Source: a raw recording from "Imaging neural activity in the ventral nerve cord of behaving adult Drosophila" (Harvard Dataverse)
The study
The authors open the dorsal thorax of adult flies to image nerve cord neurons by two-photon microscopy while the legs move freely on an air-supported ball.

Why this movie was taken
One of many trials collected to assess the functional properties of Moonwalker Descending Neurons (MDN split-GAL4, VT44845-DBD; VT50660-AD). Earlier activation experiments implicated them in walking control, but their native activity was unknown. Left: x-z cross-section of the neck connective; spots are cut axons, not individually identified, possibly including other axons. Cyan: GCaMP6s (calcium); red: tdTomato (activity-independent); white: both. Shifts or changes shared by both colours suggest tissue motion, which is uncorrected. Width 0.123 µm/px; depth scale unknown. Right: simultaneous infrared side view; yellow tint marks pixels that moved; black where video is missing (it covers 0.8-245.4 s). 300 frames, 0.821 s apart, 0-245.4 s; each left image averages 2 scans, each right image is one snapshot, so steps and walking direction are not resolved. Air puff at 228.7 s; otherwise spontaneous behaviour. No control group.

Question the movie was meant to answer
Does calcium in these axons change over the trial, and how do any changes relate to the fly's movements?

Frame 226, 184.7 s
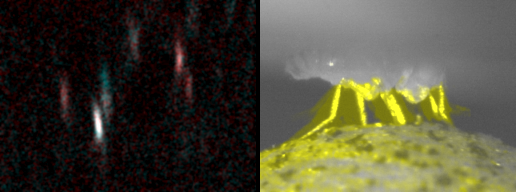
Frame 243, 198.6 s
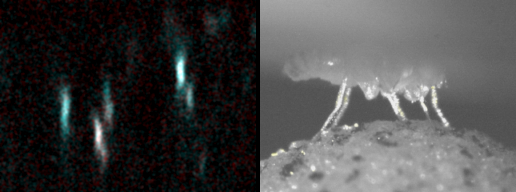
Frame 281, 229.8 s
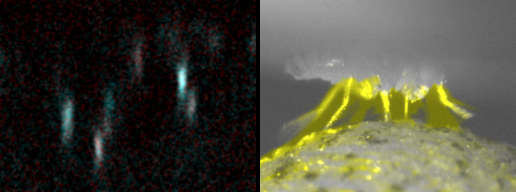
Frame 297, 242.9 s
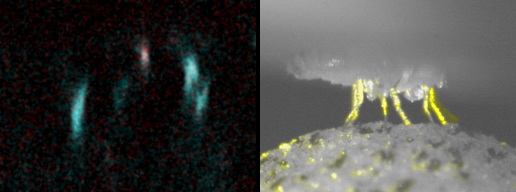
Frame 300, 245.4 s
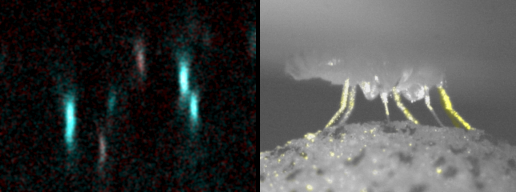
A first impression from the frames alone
High calcium is sustained during vigorous movement several seconds after the puff. Seen: calcium falls by about 232-234 s as the fly walks after the puff, recovers from 235.6 s as the ball slows, and stays high from 238 to 241 s although the legs and ball are moving vigorously again. The central axon stays tdTomato-dominated, so there is no general shift toward GCaMP6s. Inference: this is the strongest exception to low activity during walking. It could mark a delayed retreat, a turn or a strategy change after a threat. There is one puff in the trial.

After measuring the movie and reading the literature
Fly nerve calcium rises again while still walking
In one recording, about seven seconds after a single air puff, calcium in three spots in a fly's neck nerve rose and stayed high although the fly kept moving; smaller rises of the same kind occur during movement without a puff, so a link to the puff is untested.

First, what is missing. There is one puff in one fly, no puff-aligned comparison can be made, and walking direction could not be recovered for 238-241 s. The cause is therefore untested.

The observation is real. After the puff the fly walked fast and calcium in the lone and paired spots fell, the lone ratio reaching 0.78 at 234.7 s. It climbed past 2 by 237.2 s and stayed at 1.9-2.3 through 242 s, in 3 of 3 responsive spots, while red stayed in its usual range. The ball slowed at 235.6-237.2 s but did not stop, then moved more again, with one very fast frame. Before the puff, at most 1 of 165 moving frames reached this level, whichever boxes or background were used. After 6 earlier movement onsets, 0 reached it at the same latency.

Processing is unlikely to have made it. Each picture averages two scans, and walking splits or smears spots, but that affects both colours. The slice plane also shifted; the same shift near 172-175 s brought no rise, although one at 128-131 s accompanied a smaller one. A stop shorter than one frame cannot be seen directly, but a rest-driven decay model, admittedly crude, needs more than an invented three-frame stop. The deep central spot scarcely changes all trial, so it shows stable channels, not selective silence.

The other movies make it less special. Eight smaller events, seen in both scored spots, occur during movement in 3 of 3 puff-free movies, and one more in this trial before the puff (examples). The post-puff event is the largest of these 10, 3.0-3.6 times the moving level against 2.0-2.7. That leaves room for a puff effect, but rank alone cannot show one.

Two simple explanations did not hold up. Slowing preceded this rise, but only 5 of 10 other slowings were followed by one, and slow walking at 135-165 s had low calcium. Net backward rotation at frame resolution went with low, not high, calcium in 7 of 7 pairs, though shorter reversals are invisible.

The nearest work is the source paper: correlated MDN events before brief backward walking. Its analysis omits each experiment's last 10 s, probably including most of this event. What is left as new is a single large episode. The original ball velocity and other puff trials would settle whether it was a retreat, a turn or unrelated to the puff.

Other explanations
1. Brief backward stepping or retreat (the paper's account of MDN events). About 20%. For: the published average; net ball rotation per frame fell to -9, -3, -9, -6 deg in frames 287-291, which leaves room for brief reversals; slight backward-direction drift at 296-300 if the head is at right. Against: frames 291-295 could not be registered; 7 of 7 slow pre-puff pairs with at least 4 deg backward rotation had low lone G/R (0.39-0.72); rho(pitch, calcium change) was -0.25 to -0.35, the wrong sign for a simple backward rule. Those tests use 0.82 s steps and miss short reversals.

2. Delayed effect of the puff or a change of strategy. About 12%. For: largest of 10 events, 0 of 6 earlier bouts alike. Against: one puff, no comparison trial, smaller events without a puff in 3 of 3 other movies.

3. Hidden brief stop plus slow indicator decay. About 8%. A rest-driven model fitted before the puff predicts 0.60-0.66 for the lone spot in frames 291-296; a one-frame hidden stop gives 0.69-0.92 from frame 291 (peak about 1.2 at 289); an invented three-frame stop peaks at 1.57. Observed mean 2.15. Model R2 only about 0.5, and it also underpredicted frames 297-300. A real three-frame stop at 39-41 s raised the lone spot only from 0.62 to 1.06.

4. Motion, focus or averaging artefact. About 5%. Against: stable red, three spots together, large-box result unchanged, and the same plane shift at frames 183 and 211-214 with lone G/R 0.41-0.53. For: a plane shift also accompanied the rise at frames 157-161 (1.20-1.44).

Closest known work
Nearest: PMC6197219 (opened), the source paper: same neurons, reporters and dataset; correlated MDN events before brief backward walking. Differs: event averages. Left as new: one large sustained event during movement after a puff, direction unresolved.

PMC9605690 (passages read): about 100 descending axons; most encode walking, very few resting; backward walking not analysed. Not MDN-specific.

PMC10076225 (passages read): ascending neurons encoding resting or puff responses, same preparation; not descending.

PMC7710706 (passages read): MDN outputs and backward walking; no native post-puff calcium in the passages read.

PMC13001486 (passages read): synchronous firing of four MDNs; fits co-activity of spots.

PMC11446846 (passages read): halting neurons with activated MDN; no native MDN recording in the passages read.

Sen et al. 2017 (visually evoked retreat) is known only from the reference list; not opened.

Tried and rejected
Could not be run: puff-aligned comparison (one puff), full-rate ball velocity (not in the movie). Failed: planar and spherical ball registration in most fast frames, including 291-295; unrelated pairs sometimes score 0.65-0.71, so single fits are weak. Came out against or weak: slowing as predictor (5 of 10), net backward rotation. Rejected as sufficient: hidden stop with slow decay, plane shift, box and background choice. Upper central and top spots have too little signal for a usable ratio.

